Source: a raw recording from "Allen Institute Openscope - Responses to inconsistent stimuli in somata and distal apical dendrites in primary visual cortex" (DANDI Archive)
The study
Head-fixed mice were habituated over days to repeating visual stimuli with consistent features. Inconsistent events were then introduced during two-photon imaging of pyramidal neurons in primary visual cortex, in cell bodies or distal apical dendrites of layer 2/3 or layer 5. The study asks how each compartment responds and how this changes with experience.

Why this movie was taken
It is one of 50 sessions from 13 mice, session 1 of 6 deposited for this animal; the excerpt was not chosen for what it shows. Awake female mouse 411400 (Rbp4-Cre_KL100;Camk2a-tTA;Ai93, 82 days old), layer 5 distal apical dendrites, 20 µm deep. GCaMP6f brightens when calcium rises. Left: fluorescence. Right: the same field as dF/F against each pixel's median in the clip, 0 (black) to +76% (white), dim pixels damped. Pixels are 1.04 µm. 160 frames cover 0 to 47.47 s, about 0.3 s each (9 raw frames averaged, so faster changes are blurred); motion-corrected by the authors, lightly smoothed. Gabor images A, B, C, D then grey, 0.3 s each, repeat every 1.5 s from 0.5 s; an inconsistent image replaces D at 13.5, 15.1 and 16.6 s. Recorded running velocity is 0 throughout; pupil diameter is 0.59 mm at first, then about 0.45 to 0.49 mm from 4 s.

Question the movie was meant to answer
Does calcium in these dendrites change with the image sequence or the inconsistent images, and if so where and when?

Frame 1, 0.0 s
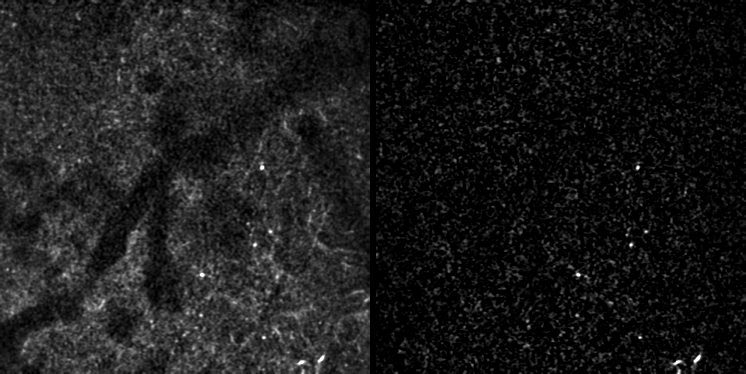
Layer 5 pyramidal neurons have their cell bodies several hundred micrometres below this plane and send apical dendrites up to branch as thin tufts in layer 1, here 20 µm under the pia. In other work, tufts receive long-range feedback from higher cortical areas, and calcium enters them through NMDA receptors and voltage-gated channels during local spikes, tuft-wide plateaus or backpropagating action potentials. GCaMP6f reports that entry but decays over hundreds of milliseconds, so it follows calcium rather than voltage. The experiment asks whether an expected A-B-C-D sequence, and then a wrong image in place of D, changes this input.

At this moment most of the tuft network is near resting calcium: fine processes form a dim mesh, interrupted by unlabelled blood vessels that branch through the field and shade what lies beneath. A sparse set is already active. Two short dendrite-like segments at the field's edge and several isolated puncta exceed their own medians, so they are not merely well-labelled structures. The puncta are probably small dendritic compartments or steeply rising branches, though layer 5 axonal boutons are possible. The images were presumably already cycling before the clip starts, so one frame cannot say whether this activity is spontaneous or driven. The wide pupil suggests raised arousal in a stationary mouse.

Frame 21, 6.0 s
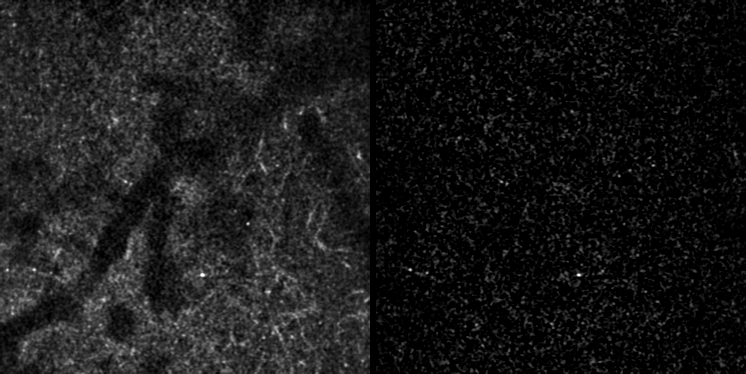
The tuft network produces a run of brief calcium transients that passes from branch to branch, then goes almost quiet. The two segments active at the start have emptied by 0.3 s. At 0.6 s an oblique process fills and is still raised at 0.9 s, when a branch at the field's edge joins it. The edge branch peaks at 1.2 s and is down to about a third by 1.5 s. At 1.8 s a cluster of short processes and a segment between the large vessels brighten together, and at 2.1 s further short segments follow as these fade. From 3.0 to 6.0 s only puncta and faint stretches exceed baseline. Calcium along a whole stretch suggests a dendritic spike or a backpropagating action potential rather than single-synapse input, though one plane cannot show how far it spread.

None of these branches fires strongly again in the next cycles, so locking to an image is not evident. Pupil diameter averages 0.59, 0.55 and 0.49 mm over successive 2 s periods, so falling arousal accompanies the quieting and the two may share a cause. One punctum beside the vessels stays elevated to about 3.0 s, dims, and is bright again at 6.0 s, probably repeated activation of a small compartment or bouton.

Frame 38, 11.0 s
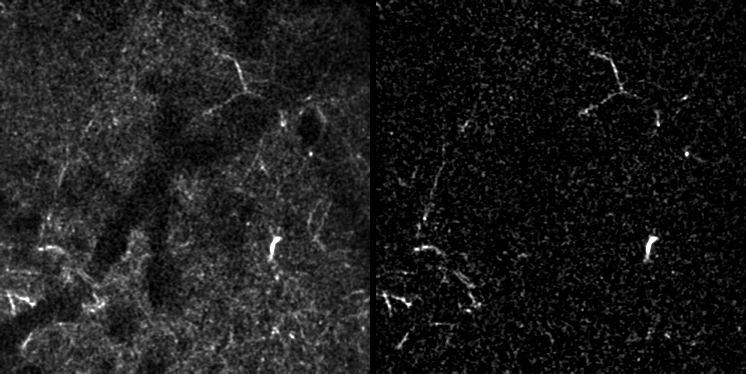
The tufts fire two strong bursts, fall silent for over three seconds, and now take up calcium across many branches at once. At 6.3 s two converging processes beside the upper round vessel load strongly, together with a short branch next to them. By 6.6 s they hold about a quarter of that signal, while a process along the large vessel's border and a group of thick segments near the opposite edge, spread over roughly 160 µm, fill instead. Such a handover within 0.3 s suggests different neurons firing in turn. Only one segment lingers at 6.9 s, and from 7.2 to 10.4 s the network is nearly silent.

At 10.7 s a few faint stretches appear. By 11.0 s a forked branch, a cluster of segments, one thick, very bright piece and the same oblique process that fired at 0.6 to 0.9 s have risen within one 0.3 s step. Vessel outlines and the resting loop keep their place, so this is calcium entry rather than tissue movement. Plateaus or backpropagating bursts in a few neurons are likely; in other V1 work, branches of one layer 5 tuft nearly always share their transients (PMC6974354). The looped branch stays near baseline, so recruitment is selective.

No inconsistent image has appeared. The event falls near the grey-to-A transition, but that phase was quiet one and two cycles earlier, so a regular response seems unlikely.

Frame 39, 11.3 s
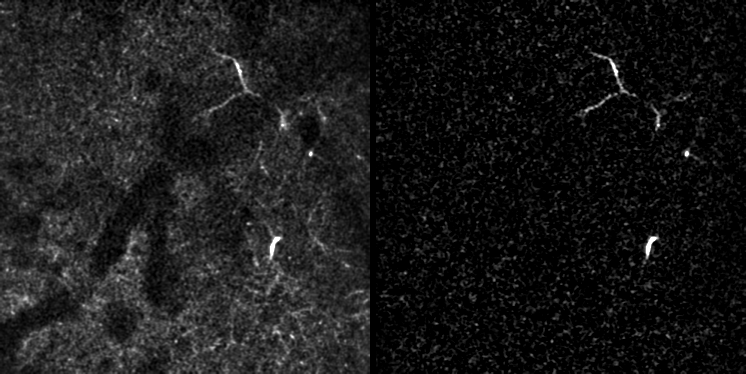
The tuft branches that rose together now part in time, showing that at least two sets were firing. The forked branch brightens a little further along its stem, and the thick piece keeps about nine tenths of its signal; the short process between the fork and the round vessel and the punctum below it also stay elevated. The cluster on the opposite side and the oblique process, in contrast, fall to about a sixth or less within one 0.3 s frame.

A simple explanation is that the two sets filled at different moments inside the previous frame. The cluster probably loaded early and was already being emptied by extrusion and buffering, while the fork and thick piece loaded late and are still near their peak. The vessel outlines and looped branch have not moved, so brain movement need not be invoked. The fork and short process are roughly in line and may belong to one dendrite, although this plane cannot confirm it. The two sets are therefore more likely tufts of different neurons active within a few hundred milliseconds than one tuft-wide event. No inconsistent image has yet appeared.

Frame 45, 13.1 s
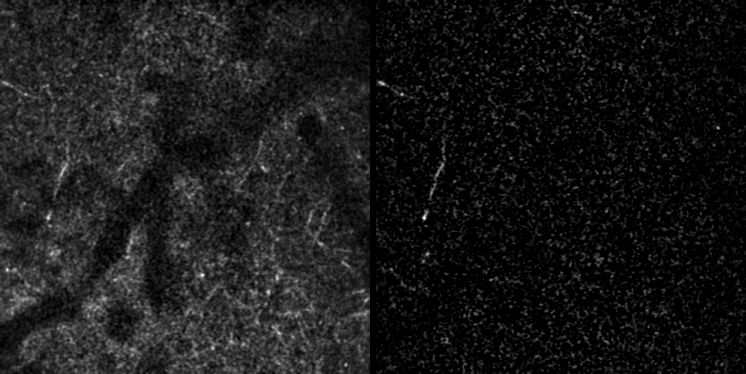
The tuft moves from one small set of active branches to another, still before any inconsistent image. By 11.6 s the fork and punctum have emptied and the thick piece keeps about a fifth of its signal; 11.9 s is quiet. New calcium transients then rise in a pair of segments at the field's edge (12.2 s) and in a beaded process near the opposite edge, which builds from 12.2 to 12.5 s and fades over several frames, as expected for a GCaMP6f transient.

At 13.1 s two branches fire together, the oblique process and the thin branch at the field's edge. These are the same two that were active together at 0.9 s, and the oblique one also took part at 11.0 s. Repeated pairing suggests that they belong to one neuron or share input, and calcium along tens of micrometres fits a dendritic spike or a backpropagating burst. Both were silent one cycle earlier (11.6 s) and in most cycles between, so a regular image response is not evident. What returns is the set of branches, not a fixed moment in the sequence.

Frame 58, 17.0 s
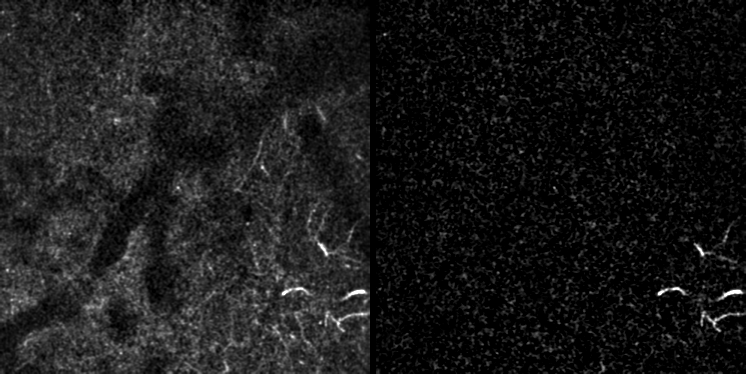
Two strong groups of tuft branches fire in this interval, one around the first inconsistent image and one after the third. At 13.4 s a branch about 90 µm long beside the lower round vessel and several parallel processes along the large vessel load strongly. That frame averages 13.4 to 13.7 s, and the image appears at 13.5 s. Only about a sixth of the signal remains in the next frame, so calcium probably entered early, around or before image onset. A very fast response cannot be excluded.

By 17.0 s, about 0.4 s after the third inconsistent image begins, a compact group of branches fills almost at once, having been at baseline at 16.7 s. They span roughly 120 µm and include curved stretches, a branched process and the lower end of the looped dendrite, whose arms barely rise. Several were faintly visible at rest and the loop keeps its form, so calcium entry explains the change. Co-activation suggests a plateau or backpropagating burst, probably in one neuron or a few, although the connections lie outside this plane.

The second inconsistent image is followed by near silence (15.2 to 16.4 s), and the equivalent delay after the first brings only weak puncta. Different branches at different delays, with strong events earlier too, do not establish a response to the wrong image.

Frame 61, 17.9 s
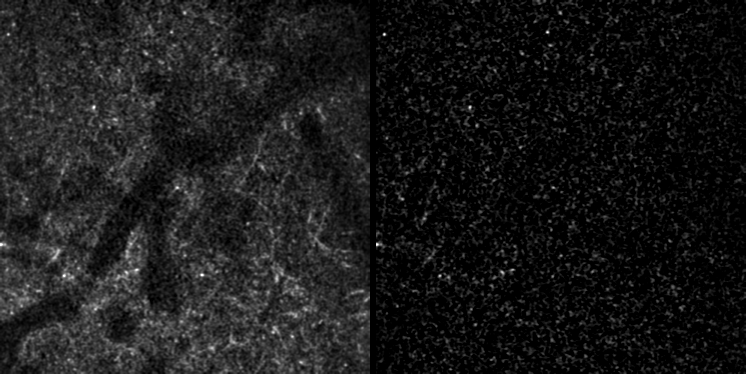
The tuft branches clear their calcium and return to baseline within about 0.6 s, so the event after the third inconsistent image was brief. By 17.3 s the lower end of the loop has fallen to about three fifths of its peak and the finer branched process has dimmed, while the two curved stretches keep about four fifths; all are near baseline at 17.6 s. The high remainder at 17.3 s suggests that calcium entered late in the previous frame, and extrusion and buffering then removed it quickly. The resting mesh and vessel outlines stay in place, so the loss reflects calcium leaving rather than dendrites leaving the plane.

A punctum beside the vessels rises at 17.3 to 17.6 s and fades by 17.9 s, out of step with the branches, as a separate small compartment or bouton would. The regular sequence has probably resumed. At 17.9 s the oblique process that fired at 13.1 s is faintly raised, together with short pieces at the field's edge that were also active at 14.9 s, so weak activity returns to branches used before.

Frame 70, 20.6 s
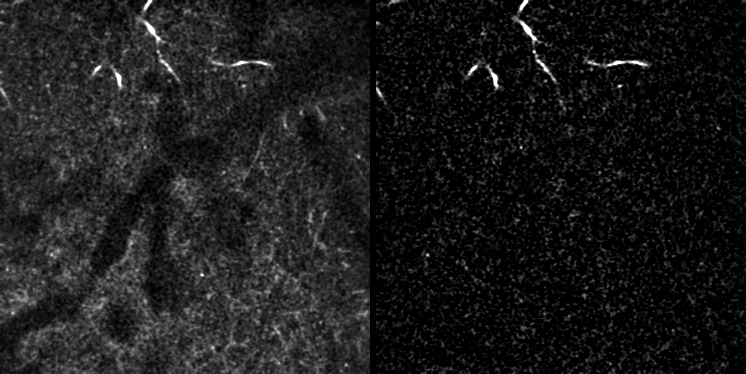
Activity passes through several tuft groups and ends in the brightest event near this edge so far. At 18.8 to 19.1 s one short segment beside a vessel fires, a segment that was dimly active at 6.3 s. From 19.7 s an upright branch and short pieces near it rise, and by 20.0 s they are strong, with two thick segments at the opposite edge. At 20.3 s these are fading while an arched branch, a long oblique process and a transverse one hold about a third of their coming signal. By 20.6 s the same stretches are intense, joined by a segment at the adjacent edge, so the group spreads over nearly 300 µm.

Matching shapes at 20.3 and 20.6 s, in tissue that has not shifted, mark real calcium entry. A tuft plateau or backpropagating burst in one neuron is possible, since layer 5 tufts span several hundred micrometres in other work, but neighbouring neurons firing together would look the same.

The rise starts near image A, about 4 s after the last inconsistent image, but the first branches were active before A, and all were silent one cycle earlier. Spontaneous activity therefore explains it better than either stimulus.

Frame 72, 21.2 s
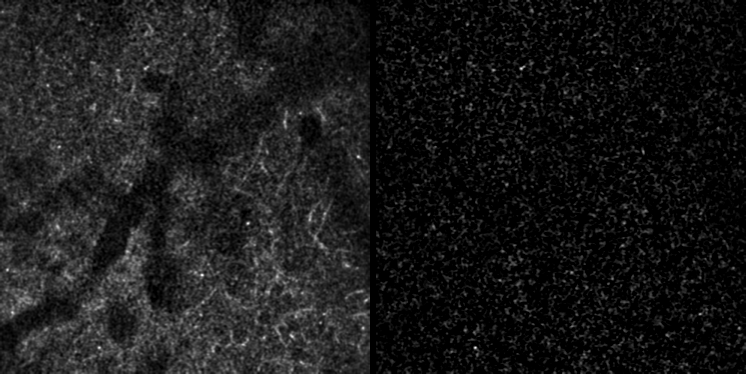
The tuft group near the field's edge returns to baseline within about 0.6 s, leaving the network quiet. By 20.9 s the arch and the oblique process hold about a fifth to a quarter of their peak and the transverse process even less; by 21.2 s all are dark. Extrusion and buffering lower the calcium, and a loss of four fifths in one 0.3 s step suggests that entry had stopped early in the 20.6 s frame. This is on the quick side for GCaMP6f but is shared by other bright events here, such as the cluster of 11.0 s.

The looped branch, the resting mesh and the vessel outlines look the same before, during and after, so the branches did not simply leave the plane. The near-synchronous rise and fall therefore remain good evidence that these stretches were driven together.

A punctum beside the vessels stays elevated to 20.9 s, then disappears, out of step with the branches. No branch becomes active as the later images of this sequence pass.

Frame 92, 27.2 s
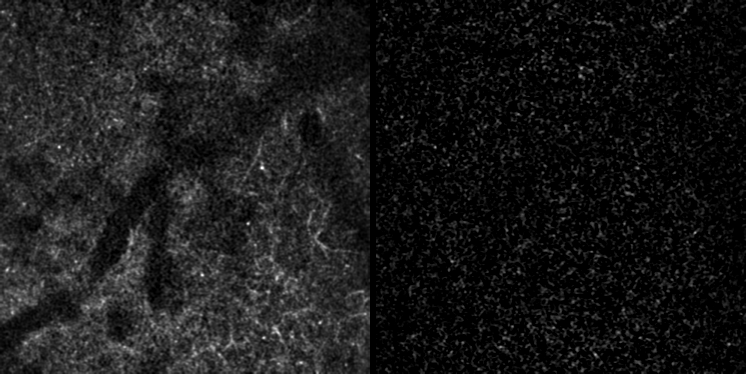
The tuft network returns to sparse, local activity, with one strong branch event near the end. A short segment beside the vessels lights at 21.8 to 22.1 s. At 23.3 s a thin, beaded process across the vessel carries raised calcium along tens of micrometres, with fainter, roughly aligned segments farther along. It is dark at 22.1 and 24.2 s, so its transient was brief, probably a local dendritic spike or backpropagating action potentials, though an active layer 5 axon could also look beaded. From 23.6 to 25.7 s the network is nearly silent, and a punctum or two rises at 24.2 and 26.0 to 26.3 s.

At 26.6 s a single branch fills along roughly 50 to 70 µm, keeps about four fifths of its signal at 26.9 s and is empty by 27.2 s. No other stretch in the field rises with it. It could be a branch-specific spike, or the only part of its tuft lying in this plane.

Neither the segment nor the beaded process recurs two cycles later (25.1 and 26.3 s), and the 26.6 s branch was silent in earlier cycles, again arguing against locking to the images.

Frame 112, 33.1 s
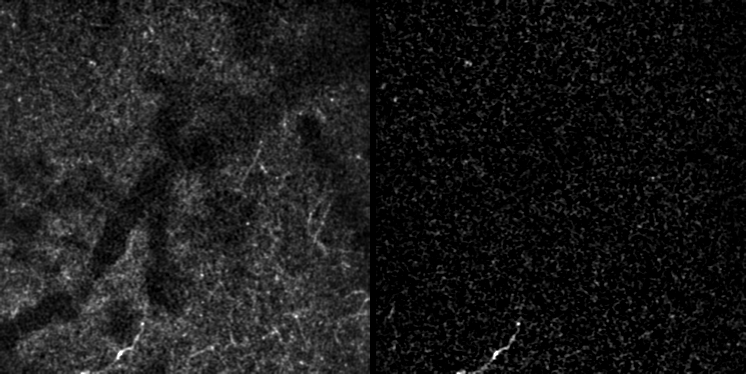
The tuft network keeps producing brief calcium events, and one earlier set of branches returns. At 27.5 s a compact cluster of short processes fires near the lower round vessel and is gone by 27.8 s. At 28.1 s a scatter of puncta rises left of the branching vessels, too fragmented to trace as one dendrite; they could be spines, short dendritic stretches or axonal boutons.

At 29.3 s two converging processes beside the upper round vessel load strongly with the short branch next to them, and keep more than half of that at 29.6 s. They have the same shape as the group that fired at 6.3 s, so one neuron, or a fixed small group, has probably fired twice. The two events fall at different points of the image cycle and the branches are silent in most cycles between, which points away from a sequence response. The punctum beside the large vessels, bright from 29.0 s, was also active at 6.3 s.

At 32.8 s a different branch fills along about 90 µm, with a swollen bright stretch, and is fading at 33.1 s. Such extended signal fits a dendritic spike or backpropagating burst. It was silent two cycles earlier (30.2 s), so consistent image locking is again unsupported.

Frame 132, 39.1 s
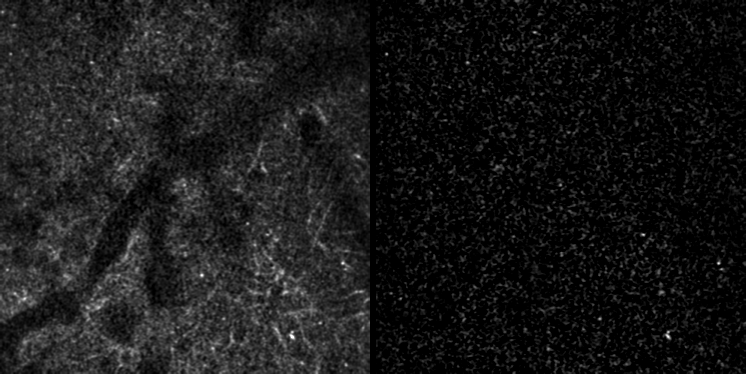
After a quiet stretch the tufts fire one spread-out burst. The branch that was fading at 33.1 s is at baseline by 33.4 s. From then until 36.7 s calcium entry is rare: a few puncta, a faintly raised process by the loop at 34.3 s and the short vessel-side segment at 35.8 s. At 37.0 s a stretch at the field's edge fires along tens of micrometres and is silent by 37.3 s.

At 37.3 s a row of short branches lights together along the lower vessels, spread over roughly 175 µm, and keeps about a third of its signal at 37.6 s. Several oblique pieces rising and falling together suggest one tuft crossing the plane, or neighbouring neurons, driven by a plateau or backpropagating burst. At 38.5 s the oblique process of 0.6, 11.0 and 13.1 s fires again, more weakly, and fades by 39.1 s, when a compact pair of puncta that was also bright at 1.8 s returns.

The branch of 32.8 s is silent two cycles later, and the 37.0 s stretch was silent two cycles earlier. The oblique process has now fired at several different points of the image cycle. Regular images therefore continue without evident phase-locked recruitment.

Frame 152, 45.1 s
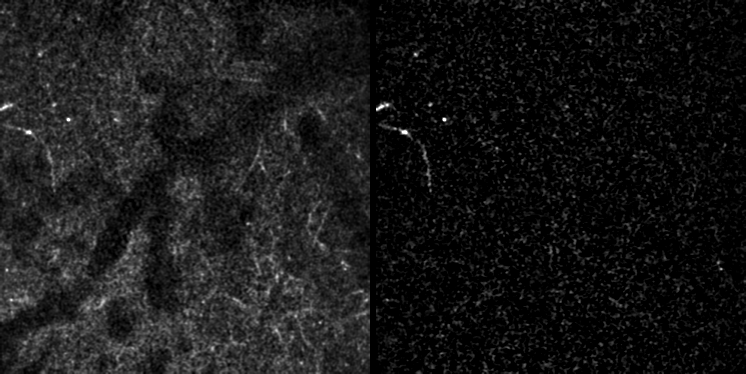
The tuft network resumes calcium entry, and the group that fired after the third inconsistent image fires again without one. After near silence at 40.0 to 40.6 s, short oblique segments above the large vessel load at 41.2 s, and one short branch below the round vessel is active at 42.1 s. At 42.7 s the two curved stretches, the branched process and the lower end of the loop fill together, in the same arrangement as at 17.0 s and at about four fifths of that strength. They fall to about a fifth by 43.0 s. Only regular images are showing, so this group does not need a wrong image to fire. Both events come a few tenths of a second after D's slot, but the group is silent in every other cycle, so a rare response to D and chance are both possible.

A thin process at the upper edge follows at 43.0 to 43.3 s. At 44.2 s a long beaded process fires, with short segments near the lower vessels that were also active at 37.3 s. A curved branch begins to fill at 44.8 s and by 45.1 s carries calcium over roughly 100 µm, with a bright spot near its bend and a short thick segment alongside. The two may belong to one neuron, and the staged rise marks real calcium entry.

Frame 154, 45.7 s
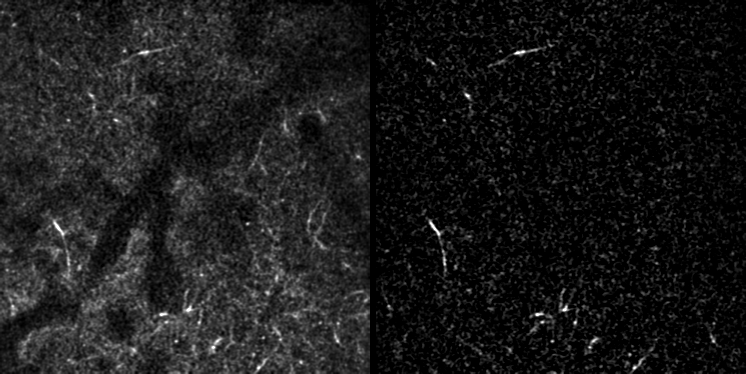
Many separate tuft branches become active together, one of the most widely scattered patterns of the clip so far, after little activity at 45.4 s. By 45.7 s a curved branch on the far side of the large vessel, a long process with a bright swelling at the upper edge, and a cluster of short segments near the lower round vessel all exceed baseline, with more pieces toward the loop. High calcium along tens of micrometres fits dendritic spikes or backpropagating bursts, and such spread would need several neurons or one very wide tuft.

The cluster repeats the one that fired at 27.5 s, so a recognisable set of branches is again being driven. Both times it rises near the start of image A, but it stays silent in the cycles between, so a rare response to A and chance cannot be told apart. All pieces arrive within one 0.3 s step while the loop and mesh stay in place, which supports calcium entry in several tufts at nearly the same moment. A shared input or a change in network state could do this.

The curved branch of 45.1 s had fallen to about a third by 45.4 s, an ordinary decline for GCaMP6f.

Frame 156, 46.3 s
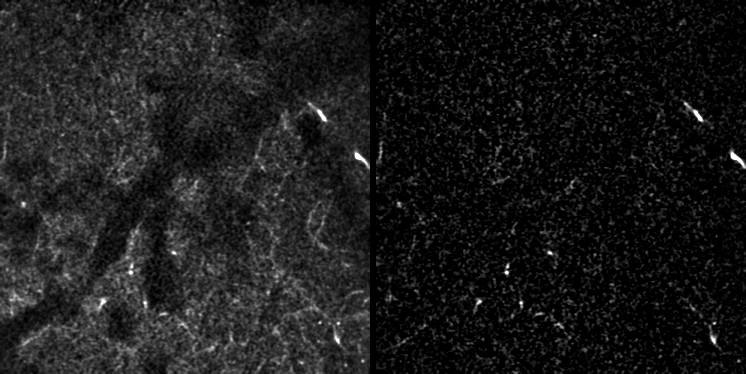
The tuft network passes calcium activity from one set of branches to another within 0.6 s. At 46.0 s the curved branch beyond the large vessel has fallen below half and the upper process is dimmer, while the cluster near the lower round vessel strengthens and extends along an oblique process. This staggered rise and fall shows that the branches of 45.7 s are not one unit: the cluster is still taking up calcium as the others clear it.

By 46.3 s that cluster is almost silent, and two thick segments, one beside the upper round vessel and one at the field's edge, become intensely bright. They are roughly in line, so they may be one dendrite leaving the plane between them, filled by a plateau or backpropagating burst. A faint signal was already present at the edge at 46.0 s. A forked process near the loop also builds from 45.7 to 46.3 s, and new puncta rise along the vessels. The resting mesh has not moved, so different neurons firing in quick succession explains the switch best. Only regular images are showing, so no inconsistent image explains it.

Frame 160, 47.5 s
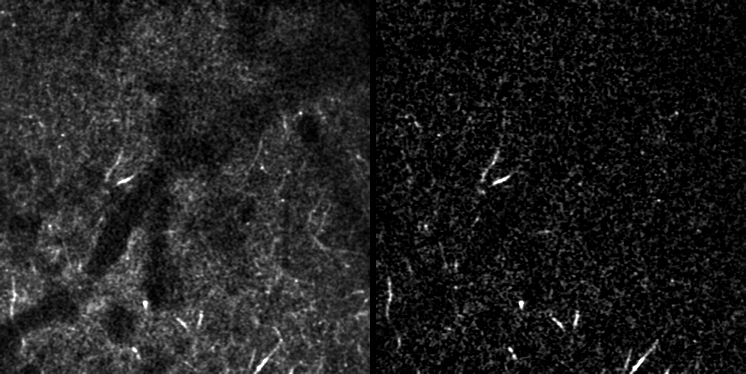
The tuft network quiets, then takes up calcium across the largest area of the clip. At 46.6 s the two thick segments dim to about a quarter to two fifths but remain in place, leaving little signal by 46.9 s, as expected of GCaMP6f decay. A forked process near the loop dims at 46.6 s, brightens to its highest level at 46.9 s and still holds about half at 47.2 s, suggesting a second spike or burst in the same branch.

By 47.5 s two processes beside the large vessel, a long one at the field's edge, short segments near the lower round vessel and an oblique process below the loop are bright, nearly all within one 0.3 s step. The loop and mesh stay in place, so several tufts probably received calcium at almost the same time. The clip ends before their decay can be seen.

Across the clip, dendritic calcium changes are brief and occur in small sets of branches, several of which return in the same shape seconds later. No consistent locking to the sequence is evident. The group active after the third inconsistent image also fired at 42.7 s with only regular images, so it shows no specific response to the wrong image.

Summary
Layer 5 pyramidal neurons send apical tufts into layer 1, where, in other work, long-range feedback, local dendritic spikes and backpropagating action potentials admit calcium. Here most of the tuft mesh rests near baseline while small, changing sets of branches fill with calcium, usually for under a second. Transients run through several branches from 0.0 to 2.7 s. Strong groups follow at 6.3, 6.6, 11.0, 13.4, 17.0, 20.0, 20.6, 29.3, 37.3 and 42.7 s, single branches at 26.6 and 32.8 s, and scattered activity from 45.7 to 47.5 s. Near silence holds from 7.2 to 10.4 s, 23.6 to 25.7 s and 33.4 to 36.7 s. Several sets return in the same shape: 6.3 and 29.3 s, 17.0 and 42.7 s, 27.5 and 45.7 to 46.0 s, and an oblique process at 0.6, 11.0, 13.1 and 38.5 s. The resting mesh and vessels stay within about 0.3 µm sideways and show no field-wide change in texture, so these are calcium changes rather than visible movement or focus shifts. Dendritic spikes or bursts are inferred; voltage and cell bodies were not recorded.

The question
This movie answers partly. Dendritic calcium clearly changes during the sequence, in individual branches, but none is recruited cycle after cycle. Returning sets fire only two to four times in about 31 cycles, some at similar and some at different image phases. Active dendrite area shows no rhythm at the 1.5 s repeat; a field-wide fluctuation near that period is below 1%, drifts in phase and cannot be separated from chance. After the third inconsistent image, a group near and below the loop brightens at 17.0 s, about 0.4 s after onset. The same group fires at 42.7 s with only regular images. A different group is bright at 13.4 s, in the frame that spans the first inconsistent image, but probably began around or before it; the second is followed by near silence. No consistent response to the inconsistent images is seen. With three trials and 0.3 s averaging, a weak or rare one is not excluded.

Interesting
First, the same branches fire together again seconds apart (6.3 and 29.3 s, 17.0 and 42.7 s). They could belong to one neuron, whose tuft fills as a unit, or to neurons sharing input. I am confident of the repeats, unsure of the cause. Sparse labelling with tracing to the soma would decide.

Second, one stretch can load while nearby processes stay dark (26.6 s). In other V1 work about 3% of layer 5 tuft transients were confined to one imaged branch (PMC6974354), so neurons whose other branches lie out of plane are likelier here than branch-specific spikes. Fast multiplane imaging of tuft, trunk and soma would test this.

Third, quiet periods alternate with clustered activity, and the pupil narrows as the first run of events ends. Shared state or feedback may gate the tufts; my confidence is low, since later clusters come with a steady pupil. Longer recordings with pupil, face and field-potential measurements, with and without stimuli, would help.

